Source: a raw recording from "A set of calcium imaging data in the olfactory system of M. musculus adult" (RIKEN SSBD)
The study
The authors use in vivo two-photon GCaMP imaging in adult mice to compare activity during nasal airflow and during odors at several dilutions, in sensory neurons, their axon terminals in glomeruli, and mitral/tufted cells.

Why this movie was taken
It is one of many recordings in that comparison, not chosen for what it shows, and may be uneventful. A tracheotomized mouse expresses GCaMP3 (brighter when calcium rises) in olfactory bulb mitral/tufted cells; that these are dendrites in glomeruli is inferred. Odor: guaiacol 1:1000 (inferred from the file label), for 12 s. Onset near 55 s is inferred from signal timing in sampled trials of the series, not recorded. Artificial sniffing, one cycle per 0.6 s (inferred); no breathing trace. Both panels show the same 414 x 24 µm strip. Top: gray fluorescence. Bottom: dF/F against the 48-53 s mean; black no change, red +30%, yellow +80%, white +150% or more, blue -25%, cyan -50%. 256 frames, 0.109 s apart, each the mean of 3 scans, cover 48.0-75.8 s of an 81 s recording. The dF/F is blurred (4 µm) with detector offset not subtracted; no motion or bleaching correction. No structure is labelled.

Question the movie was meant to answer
Does fluorescence change around the guaiacol exposure or with the sniff cycle, and if so where, when and in which direction?

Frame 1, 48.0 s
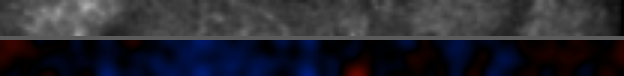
Mitral and tufted cells, the olfactory bulb's output neurons, are near their resting calcium level here, about 7 s before the inferred guaiacol onset. Each typically sends one apical dendrite into a single glomerulus, where it branches into a tuft and receives glutamate from the axons of sensory neurons sharing one odorant receptor. Periglomerular and short-axon cells shape that input, partly through inhibition, so an odor can excite some glomerular tufts and suppress others. In other work, airflow alone also drives this circuit, because many sensory neurons respond to mechanical pressure, and the output can lock to the sniff cycle.

GCaMP3 fills textured patches separated by darker gaps, consistent with dendritic tufts in several neighbouring glomeruli, one end patch being brightest; resting brightness reflects expression and depth as well as calcium, so it does not rank activity. Most of the strip lies close to its own baseline, with a shallow dip across one broad stretch and one small spot slightly above. The dip could be a phase of the sniff-driven rhythm, but one frame cannot separate that from noise or tissue movement. Guaiacol will test which tufts rise or fall beyond this airflow-driven background.

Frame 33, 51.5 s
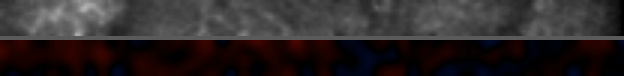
The mitral and tufted cells already pulse with the inferred artificial sniff, well before any odor. In the brightest end tuft GCaMP3 rises and falls by about 15-20% from trough to peak every 0.6 s, with peaks at 48.3, 49.0, 49.5, 50.2, 50.7 and 51.4 s. The broad middle stretch follows in step with a slightly smaller swing. The two tufts beyond the gap stay within about 3% of baseline, so the rhythm belongs to some glomeruli and not others. The baseline averages over these pulses, so their troughs read as dips below rest.

Airflow probably drives this: in other work about half of glomeruli receive airflow-evoked sensory input, in amounts that differ between glomeruli (PMC13116878). Traces of ambient odor carried by each sniff would look the same. Tissue movement is a weak alternative, because the fine processes stay in place within a fraction of a micrometre and neighbouring tufts do not pulse. No tuft shows a sustained change.

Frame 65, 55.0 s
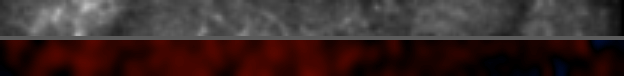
The mitral and tufted cells keep beating with the sniff, and no guaiacol response has begun. The end tuft and middle stretch give six more regular pulses, peaking at 51.9, 52.6, 53.1, 53.8, 54.3 and 55.0 s. GCaMP3 reaches about 4-9% above rest in the end tuft and falls to about 10% below it between pulses. The rise at 55.0 s coincides with the inferred odor onset but arrives on the beat and is no larger than its predecessors, so it is airflow-driven background.

The pulses stop near the dark gap bordering the middle stretch. The late tuft beyond it stays within about 2% of rest, and the far tuft shows only two weak rises of 5-7% near 53.1 and 53.7 s. That boundary favours glomerulus-specific sensory input over a shared change in illumination or focus. The end tuft's average slides down by a few percent over these seconds, which could be bleaching or mild adaptation; the middle stretch shows no such slide.

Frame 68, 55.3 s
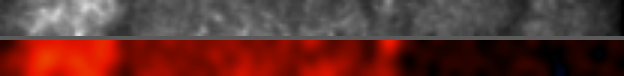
The mitral and tufted cells now show their first calcium rise clearly above the sniff-driven background, in some glomeruli and not others. At 55.1-55.2 s the early tufts fall back to about rest, as they do after every pulse. Then, within one 0.11 s frame, GCaMP3 jumps to about 30-35% above rest in the brightest end tuft, roughly 15-20% across the middle stretch, and over 20% at a small spot in the gap beyond it. The two tufts past that gap stay near baseline.

The step begins about 0.3 s after the last airflow pulse, just where the next upswing is due, so guaiacol probably arrives with that sniff. It is already about three times the height of the recent airflow peaks, too large for the ordinary rhythm. So abrupt a rise probably reflects a synchronous volley from sensory axons, depolarizing the dendrites and letting calcium in. Its stop at the gap fits receptor-specific glomerular input, and focus drift is unlikely because the fine processes stay in place. Onset was itself inferred from such signals, so the odor's true delay is unknown.

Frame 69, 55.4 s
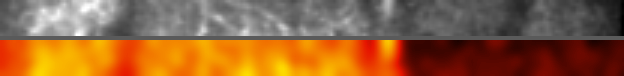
The responding mitral and tufted cells are still loading calcium, and the middle stretch has nearly caught up with the end tuft that led. In one more 0.11 s frame GCaMP3 climbs from about 40% to 70% above rest in the end tuft and from about 20% to 60-70% across the middle stretch, where fine dendritic branches now stand out. The end tuft's lead could mean earlier or stronger axonal input, though GCaMP3's own slow rise blurs timing on this scale.

The event is now several times larger than any earlier fluctuation, which favours guaiacol over airflow alone. Its edge stays sharp just past the bright spot: the two tufts beyond rise only about 10%, which could be weak input, scattered light or background. That contrast fits receptor-specific excitation, probably sensory glutamate amplified by dendritic coupling within each glomerulus. The dark gaps inside the active region rise less, as expected with fewer dendrites, although the unsubtracted offset also lowers dF/F in dim tissue.

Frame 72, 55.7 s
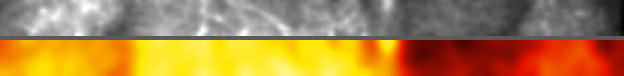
The glomeruli now separate in time: one mitral/tufted tuft is already declining, another holds near its peak, and a third is only now joining. The end tuft that led reaches about 80% above rest at 55.5-55.6 s, then drops to roughly 60-65% at 55.7 s. The middle stretch overtakes it, peaking near 90-100% at 55.6 s and staying close to that. The far tuft climbs steadily from about 10% to 40%, while the tuft between it and the active region stays near 10-15%.

That low tuft in between makes scattered light an unlikely cause of the far rise, so I would revise my earlier reading: the sharp edge marks one weakly responding glomerulus, not the limit of the response. The late tuft probably receives less sensitive sensory input, recruited as odor builds up, or slower multisynaptic excitation. The leader's drop may reflect fading sensory input after the sniff or periglomerular inhibition, but it rests on one frame.

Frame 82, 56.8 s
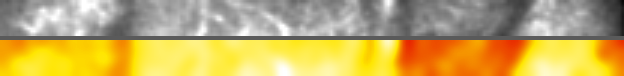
The odor response in the early glomeruli now rides on the sniff rhythm, amplified, while the late ones are still building. In the end tuft GCaMP3 recovers from about 60% to 95% above rest at 56.1 s, falls to about 57% at 56.4 s, rebounds to nearly 90% at 56.7 s and is falling again at 56.8 s. The middle stretch follows in step, at roughly 120%, 87% and 116%. These swings of 30-35% are about twice those produced by airflow alone and keep the same 0.6 s beat, so the leader's earlier drop was a between-sniff trough and not lasting inhibition.

The far tuft climbs from about 40% to over 100%. The tuft I called weakly responding is instead a late responder: it stays below about 20% until 56.0 s, climbs to about 46% by 56.4 s, pauses, then reaches about 53% at 56.8 s. Both its climbs come as the early tufts fall and its pause comes as they rise, which argues against a shared brightness or focus change. These late mitral/tufted cells may receive less sensitive axons, recruited as odor accumulates over successive sniffs, or be released from early inhibition. In other work, repeated inhalations can recruit slowly growing glutamate input in weakly responding glomeruli (PMC8059884).

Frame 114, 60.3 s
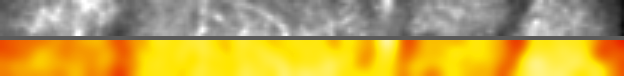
The guaiacol response now runs as two groups of glomeruli beating in opposition, while the early group slowly gives way to the late one. The end tuft and middle stretch peak together every 0.6 s, and the late and far tufts peak in each of their troughs, about half a sniff away, through every cycle of this interval. Averaged over the sniff, GCaMP3 in the end tuft declines smoothly from about 70% to 48% above rest and in the middle stretch from about 95% to 68%, with swings of roughly 25-40% around those means. The late tuft builds to a mean near 80% by 58.0 s and holds it. The far tuft crests near 127% at 57.6-58.2 s, then eases to a mean near 100%.

Opposite slow trends and opposite beats argue against bleaching, shared focus shift or a common illumination change. With odor presumably still present, the early decline probably reflects sensory adaptation or local inhibition. The half-cycle offset could come from input that reaches the late glomeruli on a different part of the sniff, or from inhibition delivered while the early group is active; calcium alone cannot separate these.

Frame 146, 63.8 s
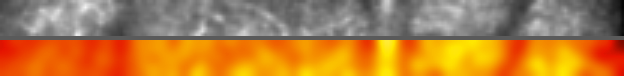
The guaiacol response is adapting at different rates across glomeruli, although the odor is presumably still present. Averaged over the sniff, GCaMP3 falls from about 68% to 55% above rest in the middle mitral/tufted stretch and from about 48% to 39% in the end tuft. The far tuft loses most, from about 100% to 66%, about half of it by 61.5 s. The late tuft holds near 82% until about 62.0 s and then eases to 70%, while the small spot in the gap slips from about 87% to 76%. Such uneven loss argues against bleaching as the main cause and fits receptor-specific sensory adaptation or local presynaptic inhibition. In other work, repeated inhalations also produce adapting glutamate input whose course differs between glomeruli (PMC8059884).

The sniff rhythm does not adapt with the mean. The early tufts still swing by about 30-35% every 0.6 s, and the late and far tufts keep peaking in their troughs, by about 20%, with unchanged timing. So steady an opposition points to a fixed phase difference between glomeruli, set by input timing or by inhibition.

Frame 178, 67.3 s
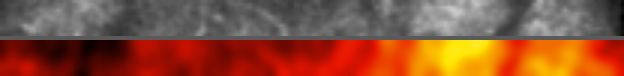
The early glomeruli abruptly lose their guaiacol drive at the end of this interval, while the late ones do not. Until 66.9 s the opposing sniff beats continue with only slow adaptation: averaged over the sniff, GCaMP3 eases from about 39% to 35% above rest in the end tuft, 55% to 47% in the middle stretch, 70% to 62% in the late tuft and 66% to 50% in the far tuft. After the last early peak at 66.9-67.0 s, the end tuft falls from about 47% to 10% and the middle stretch from about 60% to 22% by 67.3 s, already below the preceding between-sniff troughs of about 17% and 27%. The small spot drops from about 77% to 45%, so it behaves like the early group. Over the same 0.3-0.4 s the late tuft rises from about 53% to 69% and the far tuft from about 39% to 57%.

The collapse comes about 12 s after the response began, matching the stated exposure, so odor offset is the likely cause. The rise in the late and far tufts is at first their usual upswing, which again argues against bleaching or a shared focus change. Slower receptor unbinding, lingering odor or recurrent dendritic excitation could keep them active.

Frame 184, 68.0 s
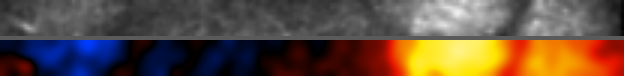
The early mitral/tufted tufts skip a sniff beat and sink to or below their mean resting calcium, while the late tuft gains more. The pulse due near 67.5 s does not appear: GCaMP3 in the end tuft slides from about 10% above rest to 11% below on average, 15-25% below in its core, and the middle stretch falls from about 22% above to about rest, with patches 5-10% below.

On average the end tuft reaches no lower than its troughs between airflow pulses before odor, so much of this dip is probably a missing airflow burst. Adapted sensory axons, inhibition or calcium-activated potassium currents could each suppress it. In other work, suppressed mitral/tufted calcium usually goes with reduced glutamate input (PMC8059884), favouring a sensory or presynaptic cause. Bleaching would not act this fast. A small process at the end tuft's edge stays about 20% above rest; it appears in the same place after odor in three repeat recordings, so it more likely belongs to a cell that keeps calcium than to chance focus drift.

The late tuft rises from about 69% to 93%, and the far tuft holds at 50-60%. Odor offset alone would not explain the rise; release from inhibition as the early group falls silent, or an excitatory off response, could. In other work, odor offset excites a largely separate set of neurons (PMC13066794).

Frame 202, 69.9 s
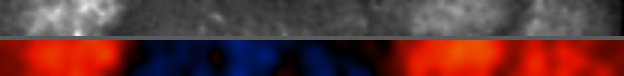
The end tuft's airflow-driven pulses return one sniff at a time, while the late and far tufts at last let their calcium go. In the end tuft, GCaMP3 peaks grow from about 5% above rest at 68.2 s to 17% at 68.7 s, 25% at 69.4 s and 31% at 69.9 s, while its troughs climb from about 12% below rest at 68.5 s to rest by 69.7 s. The pulses come about 0.6 s apart and on the same beat as before, so the rhythm kept time and only the tuft's answer to it was suppressed. Recovery of adapted sensory axons or fading inhibition would explain a return over about 2 s.

The middle stretch pulses only faintly, with a mean about 5% below rest, so the two early regions now part company. The late tuft falls from about 91% to 35% and the far tuft from about 55% to 26%, in steps with small humps in the end tuft's troughs. Odor clearance probably ends their excitation, while the opposed sniff phases persist. The edge process fades to rest by 68.6 s as the tuft's texture returns.

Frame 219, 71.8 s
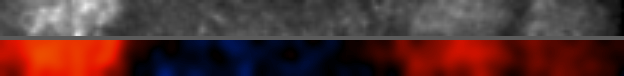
The end tuft's sniff-paced pulses reach full size, while the guaiacol response keeps fading in the late glomeruli. In the end tuft, GCaMP3 alternates between about 31-35% above rest (69.9, 70.6, 71.1, 71.8 s) and about 3-6% (70.2, 70.9, 71.4 s). The middle stretch rises and falls in step, but only from about 10% to 3% below rest, so it shares the beat and remains suppressed.

The late and far tufts do the opposite, with small humps in the end tuft's troughs, as their sniff averages fall from about 40% to 24% and from about 30% to 18%. Receptor-specific input delays or inhibition could set those phases. Respiratory movement is a poor explanation: the texture stays in place, and the tracheotomy separates the animal's breathing from nasal airflow.

The end tuft's swing of about 30% is nearly twice its 17% before odor, and its troughs sit higher, whereas the middle stretch swings about half as much as before. Odor has therefore left opposite aftereffects in two glomerular regions on the same beat. Lingering odor, rebound from suppression or changed inhibition could produce these.

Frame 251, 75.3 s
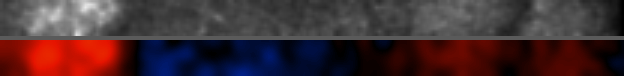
The late mitral/tufted tufts finish letting go of the guaiacol response, while the end tuft keeps pulsing strongly with every sniff. GCaMP3 in the late tuft, averaged over the sniff, falls from about 24% above rest to 13% by 73.5 s and then nearly levels off, and the far tuft drifts to roughly 10%. This slow tail probably reflects the last odor clearing and calcium being pumped out, with excitation no longer renewed.

The end tuft peaks at about 35% above rest at 72.3, 73.0, 73.5, 74.2 and 74.7 s and drops to about 4-8% between pulses, with no sign of fading over these 3.5 s. Its enhanced response to airflow therefore outlasts the odor by several seconds.

The middle stretch keeps a small in-step rhythm around a mean about 6% below rest, reaching rest only at the 74.7 s peak. That deficit does not deepen, and the stretch did not drift downward before odor, so lasting suppression or reduced sensory drive fits better than progressive bleaching.

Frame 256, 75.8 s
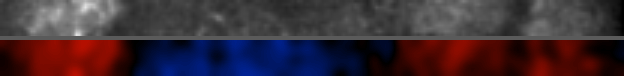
The end tuft's mitral/tufted dendrites are still riding the sniff rhythm. Their calcium reaches about 31% above rest at 75.4 s, falls to about 2% by 75.7 s and rebounds to 17% at 75.8 s. That fall over roughly 0.3 s fits half of the inferred 0.6 s sniff, with calcium cleared between bursts of probably airflow-driven input.

The middle stretch dips in step, from about 4% to 11% below rest, then partly recovers. The late and far tufts do the opposite, rising from about 6% at 75.5 s to 14-15% at 75.7 s. This opposition rules out a uniform brightness change and fits glomerulus-specific sniff phases, set by input delays or inhibition. About 8 s after the inferred odor offset, the large guaiacol excitation is gone. What remains is a stronger airflow rhythm in the end tuft, a weaker and slightly lowered one in the middle stretch, and a small opposed rhythm in the late and far tufts that was not evident before odor.

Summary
Mitral and tufted cells send apical dendrites into glomeruli, where sensory axons sharing one receptor excite them and local interneurons shape the input. From the first second, the end tuft and middle stretch pulse every 0.6 s, by about 17% and 13% from trough to peak, probably driven by airflow; the late and far tufts hardly do. At 55.3 s, on the upswing of that beat, GCaMP3 jumps in the end tuft and middle stretch, reaching about 80% and 100% above rest by 55.6 s and 95% and 120% at 56.1 s. The far tuft follows within about 0.2 s and crests near 127% at 57.6-58.2 s. The late tuft stays below about 20% until 56.0 s and averages 80% by 58.0 s. Through the odor the two groups beat half a sniff apart while the early tufts adapt and, later, the late ones. At 67.0-67.3 s, about 12 s after onset, the early tufts collapse and skip a beat while the late tuft rises to about 93%. From 68.2 s the end tuft's pulses return on the old beat and grow to about 30%. The middle stretch stays about 6% below rest, and the late and far tufts decay to about 10%. Receptor-specific input, adaptation and inhibition probably produce these differences, but the movie shows only calcium.

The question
Yes on all three counts, within the limits of inferred timing. Fluorescence rises around the inferred guaiacol exposure, first in the end tuft and middle stretch (55.3 s), then in the far tuft (from 55.4 s) and the late tuft (mainly after 56.0 s). It falls at the inferred offset in the early tufts and over several seconds in the others. It also changes with the 0.6 s cycle throughout: in the early tufts before, during and after odor, except for one missed beat near 67.5 s, and in the late and far tufts from odor onward, in the opposite direction. Three repeat recordings of this field show the same sequence. Onset was inferred from such signals, so odor latency cannot be proved, and there is no odor-free trial for comparison. Without an airflow trace, locking to the sniff remains an inference from the steady 0.6 s period. Image shifts are far too small to make movement in the plane a likely source.

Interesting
1. The late tuft rises as the early tufts fall, both at 56.1-56.4 s and when they go silent at 67.0-67.8 s. This could mean less sensitive or slowly recruited sensory input plus an off response, or release from inhibition between glomeruli. The timing is clear and repeatable, the cause uncertain. Varying guaiacol concentration, imaging axon terminals in the same glomeruli and blocking GABA receptors locally would separate these.

2. Early and late glomeruli alternate half a sniff apart in every cycle from about 56.5 s to odor offset, and again more weakly from 69 s. Confidence in the alternation is high; whether input timing or inhibition sets it is open. Recording airflow, changing its rate or stopping it, and imaging sensory axons and dendrites together would test this.

3. After odor, the end tuft's airflow pulses return over about 2 s and grow to nearly twice their earlier size, while the middle stretch's pulses halve and its mean stays about 6% lower. The deficit does not deepen, so progressive bleaching is a poor explanation. Odor may leave opposite aftereffects on airflow-driven activity. Confidence in the change is good, since it recurs in repeats. Longer recordings with blank trials would show how long it lasts and whether odor is required.

